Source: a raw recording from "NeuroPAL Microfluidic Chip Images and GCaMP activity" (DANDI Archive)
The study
The authors image the heads of young adult C. elegans while presenting two odours and a salt, and ask how activity across identified neurons represents chemical stimuli. The worms are NeuroPAL, a strain whose colour code lets each neuron be identified in a separate still image, not shown here.

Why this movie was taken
It is one of many such recordings, not chosen for what it shows, and may be uneventful. The worm (strain OH16230) is semi-immobilized in a microfluidic chip. All neurons carry nuclear GCaMP6s, so round spots are nuclei, brighter when calcium rises; fine specks behind the brain are probably autofluorescent gut granules. One grey panel: maximum projection of 21 planes 1.5 µm apart, so nuclei at different depths can overlap. Spinning-disk confocal, 4 volumes a second, 3 averaged per frame (about 0.75 s a frame), so faster changes are blurred. The clip is an excerpt of 0 to 179.2 s on its own clock. Pulses: 160 mM NaCl 19.8 to 29.8 s; 2,3-pentanedione 79.8 to 89.8 s; 2-butanone 139.8 to 149.8 s. Pixels 0.267 µm, enlarged 2x; fixed contrast, gamma 0.7; no motion or bleaching correction by the preparers. The picture may be rotated or mirrored.

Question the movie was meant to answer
Does the brightness of any head nuclei change around each chemical pulse, and if so which nuclei, when and in what direction?

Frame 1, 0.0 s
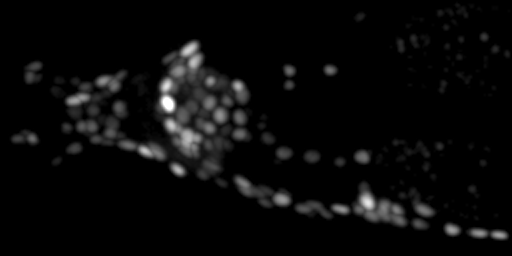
The head nervous system of this worm is in its pre-stimulus state, about 20 s before the salt pulse. The nose lies at the narrow end. Behind it sits the anterior ganglion, then a dark gap that is probably the nerve ring, where neurons synapse but few nuclei lie. The dense cluster beyond holds the lateral, dorsal and ventral ganglia. Ventral nuclei continue backward, probably through the retrovesicular ganglion into the motor neurons of the nerve cord.

Amphid sensory neurons keep their cell bodies in the lateral ganglia and send dendrites to the nose, where chemicals bind receptors. Depolarization admits calcium, and nuclear GCaMP6s reports it with a lag. In other work, ASEL responds to salt rises and ASER to falls; AWC is inhibited by attractive odours and rebounds at removal, with 2,3-pentanedione and butanone favouring different members of the AWC pair. Interneurons such as AIY, AIB and AVA then pass these signals toward motor output. The pulses test which nuclei follow each chemical.

One nucleus at the front edge of the main cluster is saturated, and several neighbours and a ventral one are bright, while most are dim. These neurons may be spontaneously active or simply express more GCaMP; one frame cannot distinguish these, nor identify them.

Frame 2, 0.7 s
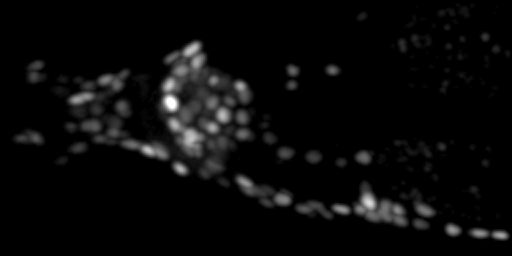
The worm's head draws back slightly, still about 19 s before the salt. Nuclei of the anterior ganglion and main cluster shift tailward by roughly 0.7 to 0.9 µm, while those of the posterior nerve cord move only about a third as far, so the tissue shortens a little along its length rather than sliding as a block. Body-wall or pharyngeal muscle probably produces this, since the chip only partly restrains the animal; slow settling in the channel is another possibility.

Some neurons are already changing. Two neighbouring nuclei in the middle to rear of the main cluster gain about two-fifths in signal in this single step. The front-edge nucleus's dorsal neighbour and the second nucleus from the dorsal tip lose nearly a fifth, as do several others, while most nuclei hold steady. A calcium rise in the pair and calcium clearance in the others would explain this, but movement also alters how nuclei are sampled and overlap in depth, so one step can only hint at it. The saturated front-edge nucleus stays saturated, which would hide any further rise.

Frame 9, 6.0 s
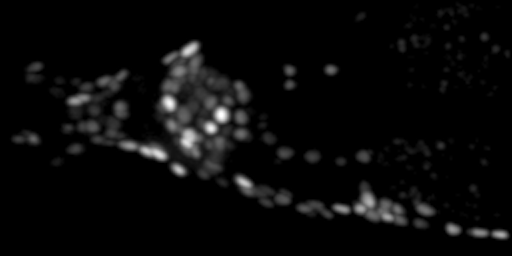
The brain is changing its activity state on its own, almost 14 s before the salt. The two neighbouring nuclei in the middle to rear of the main cluster, only hinted at earlier, brighten steadily. By about 3 to 4.5 s they are the strongest there with the front-edge nucleus; the larger then stays near saturation while the smaller begins to fade. Over the same seconds the front-edge nucleus and its dorsal neighbour dim, as does one at the cluster's rear edge, while ventral nuclei beneath the nerve ring brighten. In the posterior ventral group, the brightest nucleus dims as two neighbours rise slightly.

These opposite changes among adjacent cells, with little further movement, favour real calcium changes over motion or bleaching. In other immobilized worms, forward- and reversal-related neurons alternate spontaneously; this may be such a switch, but without identities that is a guess. Similar shifts during a pulse would therefore not by themselves show a chemical response.

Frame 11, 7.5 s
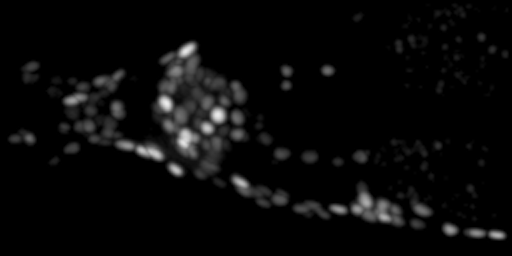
The brief activation of the two neighbouring nuclei in the middle to rear of the main cluster is now ending, about 12 s before the salt. The larger leaves its near-saturated level and the smaller keeps fading, both step by step, while most neighbours hold steady. These neurons have probably become less depolarized, so calcium entry falls while pumps clear what remains; GCaMP6s and the nuclear location slow the readout, so electrical activity probably dropped earlier. Their roughly matched rise and fall suggests shared input or coupling, though the smaller began fading first. The front-edge nucleus does not recover as they fall, and even dims slightly, so this interval gives no support for a simple two-state switch between them.

The worm also slides about 0.7 to 0.9 µm noseward, with the nose moving only slightly farther than the cord, nearly as a block. Such a small shift, with little change in most nuclei, is unlikely to explain the pair's selective dimming.

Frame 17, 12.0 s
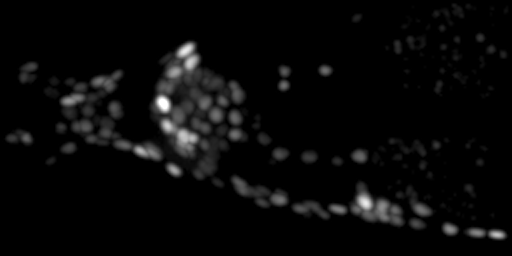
The brain returns toward its earlier activity pattern, with salt still about 8 s away. The pair in the middle to rear of the main cluster falls to the level of its neighbours, fast until about 9.7 s and then slowly, as expected if calcium is being cleared after input has stopped. From about 9 s the front-edge nucleus climbs back to saturation, and the nucleus just ventral to it and one near the dorsal tip brighten too. Ventral nuclei beneath and just behind the nerve ring dim. In the posterior ventral group, the largest nucleus brightens strongly while neighbours fade.

Several of the changes seen by 6 s have thus reversed, so the front-edge recovery was delayed rather than absent, and my earlier doubt about a switch was premature. Opposing neuron groups are probably alternating, perhaps linking head interneurons to cord motor neurons, though identities are unknown. The head's final noseward stretch of about 0.5 µm comes too late to explain these gradual changes.

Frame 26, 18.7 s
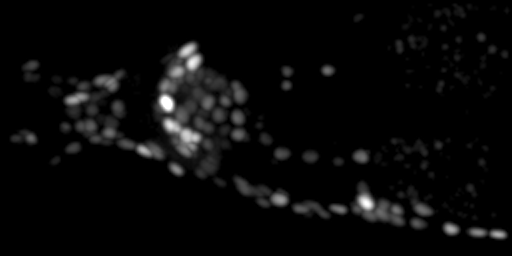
The brain settles into the activity pattern it regained by 12 s, and this is nearly the last view before the salt arrives about 1 s later. The front-edge nucleus stays saturated, its neighbours just dorsal and ventral brighten modestly, and the second nucleus from the dorsal tip climbs gradually. The earlier active pair in the middle to rear of the main cluster stays low, the larger still fading a little. In the posterior ventral group, the largest nucleus holds near saturation while neighbours behind it keep dimming, mostly early on.

These slow, opposite drifts suggest that one set of neurons remains depolarized while another clears calcium, probably within a sustained network state. The head also draws back, mainly at the end, by about 0.9 µm near the nose and 0.3 µm in the cord, too late to cause the drifts. For the salt test, the baseline is therefore not flat, and a further rise in the saturated nucleus would be hidden.

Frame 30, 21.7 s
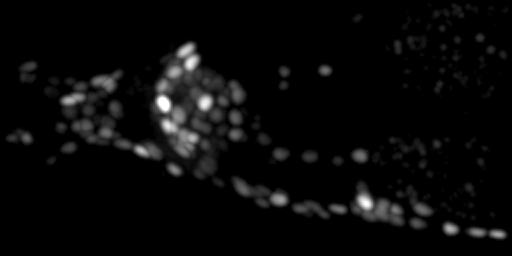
Salt reaches the nose at 19.8 s, and the brain now shows its first candidate chemical response. A nucleus in the middle of the main cluster is unchanged at 20.2 s, brighter at 21.0 s and near the top of the range by 21.7 s. The nucleus just behind the saturated front-edge one rises more modestly over the same frames, while one in the bright ventral group of the cluster dims, mostly between 20.2 and 21.7 s.

This timing fits receptor activation, depolarization and calcium entry, delayed by the nuclear sensor. The strong riser could be a salt-on sensory neuron such as ASEL, and the dimming cell one inhibited by salt or losing input, but these identities are guesses. One trial in a spontaneously active brain cannot prove causation.

The head also stretches noseward, about 0.9 µm near the nose and 0.2 µm in the cord, but most neighbours and the posterior ventral nuclei stay steady, so motion alone is an unlikely cause.

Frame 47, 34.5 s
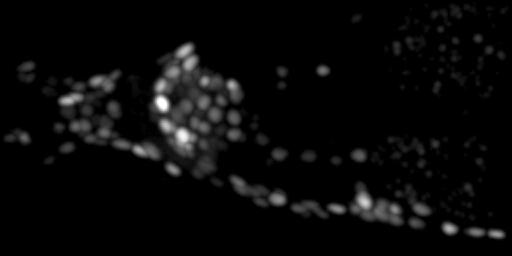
The brain now gives a candidate salt-OFF response, as its salt-ON response ends. The mid-cluster riser stays near its peak from about 22 to 27 s, loses about a quarter of its signal before salt leaves at 29.8 s, then falls fastest around removal and nears baseline by about 33 s. Its neuron probably stays active through most of the pulse with mild adaptation. ASEL decays faster after salt upsteps in other work (PMC6333676), though slow nuclear GCaMP6s would stretch a transient. A nucleus just ventral to it rises from about 23 s, holds from 26 to 31 s, then falls, perhaps as a downstream or slower responder. The modest riser behind the front-edge nucleus fades by 26 s.

A nucleus between the front edge and the former riser steps up by 30.7 s, about 1 s after removal. In the ventral group, a nucleus low throughout salt starts rising at the same time and nears saturation by 34.5 s. It lies where the cell that dimmed at onset lay, so it is very probably the same neuron; this opposite-signed pattern would suit ASER, though its identity is unproven. A small dorsal nucleus and one at the dorsal rear edge also brighten sharply by 34.5 s, but they had been creeping up during salt, which favours spontaneous activity. Small head shifts cannot explain such selective changes.

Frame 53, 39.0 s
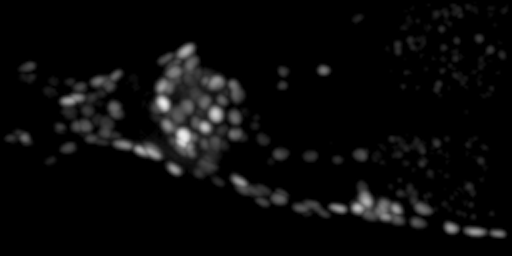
The brain switches back toward the alternative activity state seen around 6 s, now 5 to 9 s after salt removal. The small dorsal nucleus, the dorsal-rear nucleus and the front-edge nucleus's dorsal neighbour peak at about 34.5 s. As they start to fade, the same pair in the middle to rear of the main cluster brightens together, half risen by about 35.4 s and levelling off after 37.5 s. Meanwhile the saturated front-edge nucleus, its ventral neighbour and the second nucleus from the dorsal tip fade, ventral nuclei beneath the nerve ring brighten, and in the posterior ventral group the largest nucleus dims as neighbours rise.

The recurrence of this pattern strengthens the case for two opposing, coordinated neuron sets, probably linking head interneurons to motor neurons. The candidate salt-OFF nucleus stays near saturation, and one just ventral to it brightens. Salt removal could have promoted the switch, as ASER can favour reversals in other work, but the leading dorsal cells were already creeping up during salt and the earlier bout occurred without it, so coincidence remains possible. A tailward shift below about 0.6 µm cannot explain opposite changes among neighbours.

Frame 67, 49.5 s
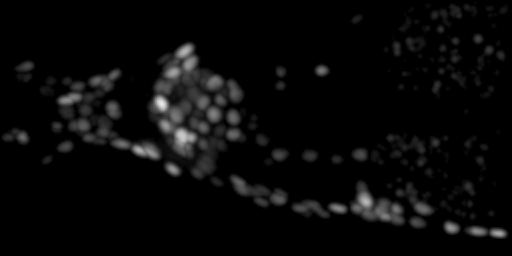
The brain ends its second bout in the alternative state and switches back, about 16 to 20 s after salt removal. The pair in the middle to rear of the main cluster stays bright until 45.7 s, then falls, the smaller slightly ahead, and nears its neighbours' level by 49.5 s. The front-edge nucleus and its ventral neighbour dim to a low around 45 s, then recover as the pair falls. The second nucleus from the dorsal tip and the largest posterior ventral nucleus also brighten by 49.5 s, while ventral nuclei beneath the nerve ring fade. This repeats the earlier return, after a longer bout, and supports opposing network states. The front-edge nucleus's dorsal neighbour, however, dims early and stays low.

The candidate salt-OFF nucleus dims gradually from about 44 s but remains fairly bright, probably through adaptation and slow calcium clearance; a nucleus just behind it brightens by 48 s. The nucleus behind the front-edge one, which rose briefly at salt onset, now climbs slowly to nearly double by about 47 s with no chemical present, so its activity is not purely stimulus-driven. The head stretches noseward by roughly 0.6 µm while the cord barely moves, too little to explain these opposite changes.

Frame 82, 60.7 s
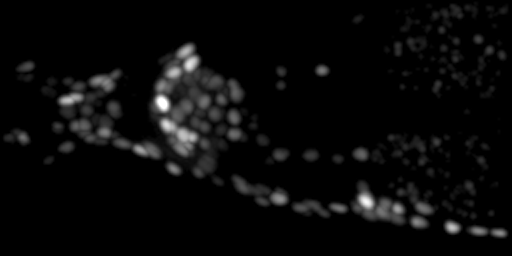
The brain completes its return to the first activity state and holds it, with no chemical present and the first odour still about 19 s away. The front-edge nucleus regains saturation by about 53 s. Over the same seconds its ventral neighbour, the second nucleus from the dorsal tip and the largest posterior ventral nucleus brighten strongly, then mostly level off. The front-edge nucleus's dorsal neighbour, low at 49.5 s, recovers later and more gradually, mainly after 53 s, so it probably belongs to this set but receives weaker or slower drive.

The opposing cells keep losing calcium: the former pair sinks further toward its neighbours, the ventral nuclei beneath the nerve ring fade a little, and several posterior ventral neighbours and the rearmost cord nuclei dim. A rise, then a plateau, suggests sustained depolarization, with calcium entry balanced by clearance, though saturation hides the front-edge nucleus's true level.

The candidate salt-OFF nucleus declines only slowly and is still fairly bright about 31 s after salt removal, so the baseline before the odour is still drifting. Movement is negligible.

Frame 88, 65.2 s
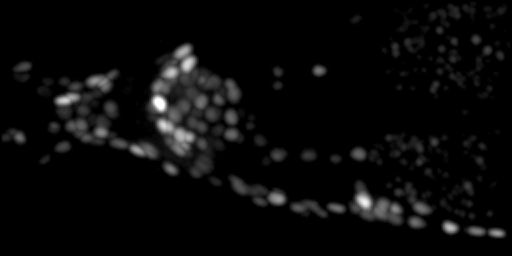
The brain holds its first activity state, with no chemical present and the 2,3-pentanedione pulse still about 15 s away. The front-edge nucleus remains saturated, and the second nucleus from the dorsal tip and the front-edge nucleus's dorsal neighbour stay near the levels they had reached. The former active pair and the ventral nuclei beneath the nerve ring remain low. Sustained depolarization, with calcium entry roughly balancing clearance, probably maintains this plateau.

The candidate salt-OFF nucleus dims slightly, through slow adaptation, bleaching or a small change in sampling. The small dorsal nucleus and the dorsal-rear one, which peaked just before the pair in the last switch, begin a faint climb. The change is too small to establish on its own, but the state may not be as steady as the plateau suggests.

The worm creeps noseward, about 0.8 µm near the nose and 0.5 µm in the cord, with the gut granules moving too, so the body mostly slides in the channel with only slight stretching.

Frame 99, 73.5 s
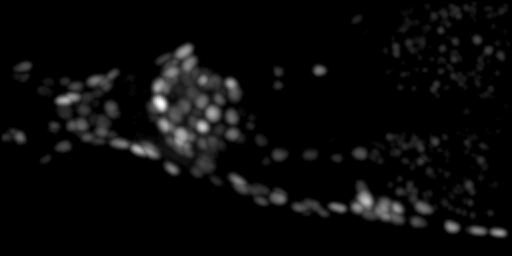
The brain starts a third spontaneous switch into its alternative state, about 6 s before the first odour. Until about 70.5 s the first state sags, with the second nucleus from the dorsal tip slowly dimming, while a small dorsal nucleus in the main cluster and one at its dorsal rear edge keep creeping up. By 72 s these two and the one touching the front-edge nucleus dorsally brighten sharply. By 73.5 s the familiar pair rises sharply, about 1 s behind them, as ventral nuclei beneath the nerve ring and neighbours of the largest posterior ventral nucleus brighten, while that nucleus and the dorsal-tip one fall faster.

The front-edge nucleus remains near saturation, so its drop may lag or be hidden. The early sag and dorsal creep may mean that weakening drive slowly released the opposing set, but that is a guess. With no chemical present, this further supports internally generated switching. Tissue shifts of about 0.4 µm cannot explain such opposite changes.

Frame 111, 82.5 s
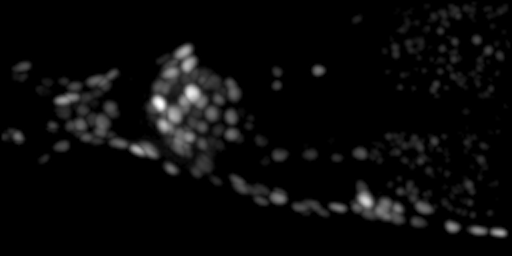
The brain cuts its alternative state short, then gives a candidate response to 2,3-pentanedione, which arrives at 79.8 s. The familiar pair peaks near 76.5 s, then fades toward its neighbours' level by 81.0 s, the smaller first. The front-edge nucleus does dim, a lagging drop, and recovers by 81.0 s. The small dorsal nucleus and the dorsal-rear one, which led the switch, fade before the pair peaks. Because the return starts before the odour, it is probably internal.

A mid-dorsal nucleus is quiet at 80.2 s, brighter at 81.0 s and near saturation at 82.5 s. The cell just behind the front-edge nucleus doubles, a dim nucleus at the rear of the anterior ganglion more than doubles, and the candidate salt-OFF nucleus, steady through this bout, loses nearly half its signal from 80.2 to 82.5 s. Receptor-driven calcium entry fits the rises; AWA is one possible odour-ON cell, as it and AWC sense this odour at higher concentrations in other work (PMC8045692). The modest riser and ventral-group fall repeat salt onset, so shared chemical sensitivity or sensing of the flow change is possible, but the strong riser is a different nucleus, about 4 µm from the salt one. The second dorsal-tip and largest posterior ventral nuclei also brighten, probably with the returning state. Noseward movement of about 0.3 µm is too small to explain this.

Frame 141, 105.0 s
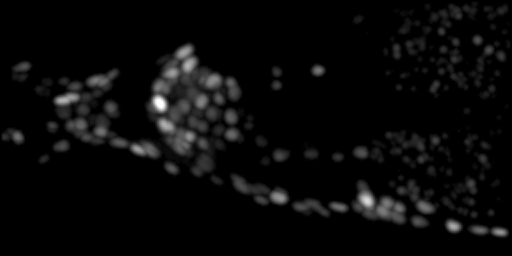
The odour-ON response ends and a candidate odour-OFF response follows. The mid-dorsal responder dims gradually while 2,3-pentanedione is still present, then fastest just after removal at 89.8 s, nearing its neighbours' level by about 94 s. The modest riser behind the front-edge nucleus and the rear anterior-ganglion nucleus also sag during the pulse and reach baseline within about 3 s of removal, so these cells probably follow the odour with partial adaptation.

A nucleus just behind and ventral to the mid-dorsal responder starts rising by 90.7 s, has more than doubled by 93.0 s and then fades slowly. It lies where the salt-ON nucleus lay, so one neuron may respond both to salt arrival and to odour removal. In other work ASEL is excited by salt and also, through AWC peptides, by benzaldehyde removal (PMC4577979). An AWC neuron released from odour inhibition, overlapping in depth, would look the same. The nucleus just ventral to it, the slower salt responder, follows and peaks near 98 s. The candidate salt-OFF nucleus stays at its low odour level with no rebound, so it treats the two removals differently.

The first network state largely persists, with the front-edge and largest posterior ventral nuclei bright. A dorsal-rear nucleus rises mainly from about 101 s, too late to be a simple OFF response; it may be spontaneous or downstream.

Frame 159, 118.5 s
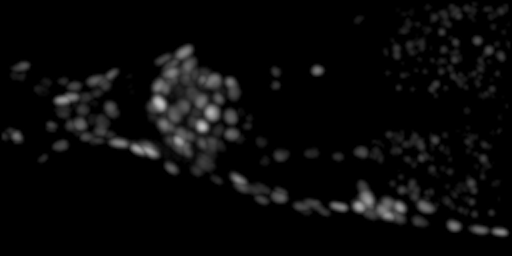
The brain holds its first activity state until about 111.7 s, then switches into the alternative one for a fourth time, over 20 s after the odour left and before butanone. By 114.0 s the small dorsal nucleus begins to brighten. By 116.2 s it, the dorsal-rear nucleus and the front-edge nucleus's dorsal neighbour are clearly brighter, while the second dorsal-tip nucleus and the front-edge nucleus's ventral neighbour fade. By 118.5 s the familiar pair rises steeply, ventral nuclei beneath the nerve ring brighten, and the largest posterior ventral nucleus dims as its neighbours rise.

The early dorsal cells already fade as the pair rises, as in the third switch, so they may help trigger the transition, though order alone cannot prove it. The front-edge nucleus falls out of saturation with little lag this time. Its dorsal neighbour brightens early again, so my placing it in the first set looks wrong; it probably acts around transitions. Movement is negligible, and neither chemical is needed for this switching.

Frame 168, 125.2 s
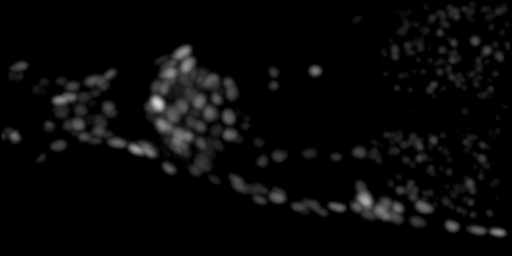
The brain ends its fourth bout in the alternative state after only about 5 s, returning to the first state about 15 s before butanone. The familiar pair peaks near 120.0 s. The smaller then fades first, both fall fastest between 121.5 and 123.0 s, and by 124.5 s they are close to their neighbours. The front-edge nucleus bottoms out around 120 to 122 s and is climbing again by 125.2 s, but remains clearly below its former saturated level. The second dorsal-tip nucleus, the front-edge nucleus's ventral neighbour and the largest posterior ventral nucleus brighten from about 122 to 123 s, while ventral nuclei beneath the nerve ring and posterior ventral neighbours fade.

The front-edge nucleus's dorsal neighbour dims while the pair is still bright, which fits activity around the transition. The candidate salt-OFF nucleus, low since pentanedione arrived, starts a slow climb that continues across the return, so it is probably not part of either network set. The short bout, with no chemical present, suggests that the alternative state is only weakly sustained, perhaps limited by adaptation or by inhibition from the opposing set. The body slides about 0.5 µm noseward, mainly at the end, too late to explain these changes.

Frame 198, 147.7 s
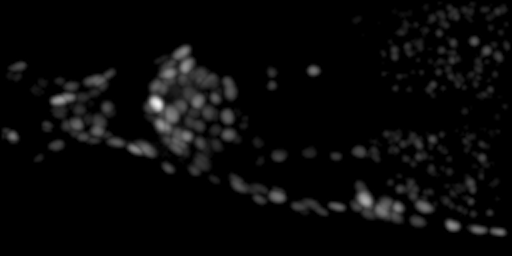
The brain holds its first activity state through butanone arrival at 139.8 s, giving a candidate odour response without a switch. The front-edge and largest posterior ventral nuclei stay bright, while the familiar pair sinks further. The ventral-group nucleus of the main cluster that has been climbing since about 120 s peaks at 140.2 s, drops steeply to about a third of that level by 144.0 s and stays low. It lies where the salt-OFF nucleus lay, so one neuron was probably spontaneously depolarized and is then inhibited, as at salt and pentanedione onset. Falling to both odours suits AWC better than ASER alone, and AWC-ON senses butanone in other work (PMC8045692), but overlap here prevents certainty.

The nucleus just behind the front-edge one more than doubles as the ventral cell falls, then eases back during the pulse. It rose at both earlier onsets, so it may be a shared downstream interneuron, such as AIY freed from AWC's inhibition, or a cell sensing flow. The rear anterior-ganglion nucleus doubles, as it did for pentanedione but barely for salt, so it may be an odour-ON cell. The salt-ON nucleus and the one between it and the front edge brighten only briefly, near 142 s, and no mid-cluster nucleus nears saturation, unlike with salt or pentanedione. Movement is negligible.

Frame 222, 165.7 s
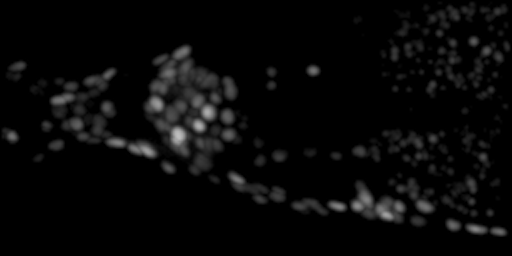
The brain gives a strong candidate butanone-OFF response, then switches state for a fifth time. The ventral-group nucleus that dimmed at odour onset is clearly brighter by 150.7 s, about 1 s after removal, peaks near 153.7 s at about four times its level during odour and then fades slowly. Inhibition followed by rebound fits AWC, probably the butanone-sensing member. It lies where the salt-OFF nucleus lay, and ASER overlapping in depth remains possible. The slower salt responder in mid-cluster follows, peaking near 157 s, as after pentanedione. The nucleus behind the front-edge one drops as the ventral cell rises, mirroring onset as AIY under AWC inhibition would. Yet it also fell at pentanedione removal with no ventral rebound, and rose around 40 to 47 s while the ventral cell was bright, so that cell cannot be its only control.

From 156.7 to 159.7 s the front-edge nucleus's dorsal neighbour rises to a transient peak while the second dorsal-tip nucleus dims; the small dorsal and dorsal-rear nuclei peak only faintly this time. The front-edge and largest posterior ventral nuclei fade, then the familiar pair and ventral nuclei beneath the nerve ring brighten through 165.7 s. AWC rebound may have promoted this, as it favours reversals in other work, but earlier switches needed no chemical. Movement is negligible.

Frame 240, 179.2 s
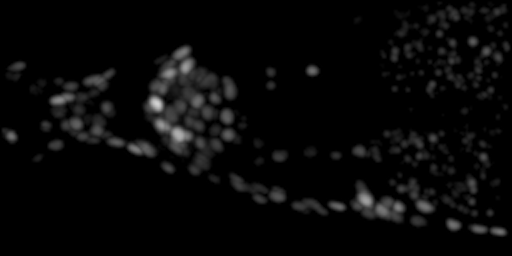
The brain ends its fifth bout in the alternative state and returns to the first, about 20 s after butanone left. The familiar pair dims slightly by 168.0 s, drops fastest by 170.2 s with the smaller again ahead, and matches its neighbours by 172.5 s. The front-edge nucleus is lowest near 168.0 s, then climbs steadily but ends well below saturation, near its level just before the bout; bleaching, an incomplete return or both could explain this. Its ventral neighbour, the second dorsal-tip nucleus and the largest posterior ventral nucleus brighten mainly between 170 and 177 s, as ventral nuclei beneath the nerve ring and posterior ventral neighbours fade. Repeated short bouts suggest a default first state that the network briefly leaves.

The butanone-OFF nucleus fades slowly throughout, without following the switch, so its neuron probably adapts as calcium clears, as a sensory cell would. A nucleus just behind it brightens during the return, as it did by 48 s, so it probably belongs to the first set. With one pulse per chemical, all the responses remain candidates. Movement is negligible.

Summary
Amphid sensory neurons turn chemicals at the nose into calcium signals, and the head interneurons and cord motor neurons add their own rhythm. Two sets of neurons alternated throughout. In the first, usual state, the front-edge nucleus, the second dorsal-tip nucleus and the largest posterior ventral nucleus were bright. In the alternative state, a pair in the middle to rear of the main cluster and ventral nuclei beneath the nerve ring were bright. The pair was above half its peak at about 1-8, 35-48, 73-79, 117-122 and 163-169 s. Three of the five bouts began with no recent chemical change, so the switching is probably internal, perhaps linked to forward and reversal commands.

On this background, a few nuclei followed the pulses. Salt and pentanedione each drove one strong rise within about 3 s, in different nuclei. One ventral-group nucleus fell at all three onsets and rebounded after salt and butanone, but not pentanedione. Many neurons, especially bright ones, were dimmer by 179.2 s, probably through bleaching.

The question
Yes, as candidates: several nuclei changed around the pulses, but each chemical came once, against spontaneous switching, and without identities.
- Salt: a mid-cluster nucleus rose (21-22.5 s), held through most of the pulse and neared baseline by about 33 s; the ventral-group nucleus fell at onset and rose after removal (30.7-34.5 s); a nucleus between the front edge and mid-cluster stepped up by 30.7 s.
- 2,3-pentanedione: a mid-dorsal nucleus rose (81.0-82.5 s) and faded by about 94 s; the ventral-group nucleus fell (80.2-84 s) and stayed low; the salt-ON nucleus rose after removal (90.7-93.0 s).
- Butanone: the ventral-group nucleus fell (140.2-144 s) and rebounded (150.7-153.7 s); the salt-ON nucleus rose slightly near 142 s.
- Shared: the nucleus behind the front edge rose modestly at all three onsets, and a rear anterior-ganglion nucleus about doubled during both odours.

Butanone's drop and rebound, free of any state switch, is the most convincing. Other worms of the dataset support parts of this: two also had anterior-ganglion nuclei excited by both odours, and one had a salt-ON nucleus that also rose after pentanedione removal. Saturation, overlap and drift limit the rest.

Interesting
1. A small dorsal nucleus, the dorsal-rear nucleus and the front-edge nucleus's dorsal neighbour peaked about 0.5 to 4 s before the pair's half-rise in all four switches seen from the start, though the first two only faintly in the fifth. The first two crept upward for about 10 s or more before the middle three switches. They may help trigger switching, or merely receive the trigger sooner. Confidence: high for the order, low for cause. Test: identify them by NeuroPAL, then silence or activate them optogenetically.

2. The same spot rose to salt arrival and to pentanedione removal, while the ventral-group nucleus fell to all three chemicals. ASEL could do the first, since AWC peptides excite it after benzaldehyde removal in other work (PMC4577979), and AWC or ASER the second; overlapping neurons could mimic either. Confidence: high for shared position, low for identity. Test: unprojected volumes with identities, repeated pulses, buffer-switch controls and AWC ablation.

3. The nose and dorsal nuclei slid about 5 µm noseward and the main cluster about 3 µm, while the ventral cord barely moved lengthwise, and gut granules became steadily brighter. Because dorsal nuclei well behind the brain moved as much as the nose, this is shear or a slow bend or roll more than simple lengthening. Light may alter the granules; a depth shift could also explain their change. Confidence: high for the movement, low for causes. Test: vary light dose, and paralyse worms.

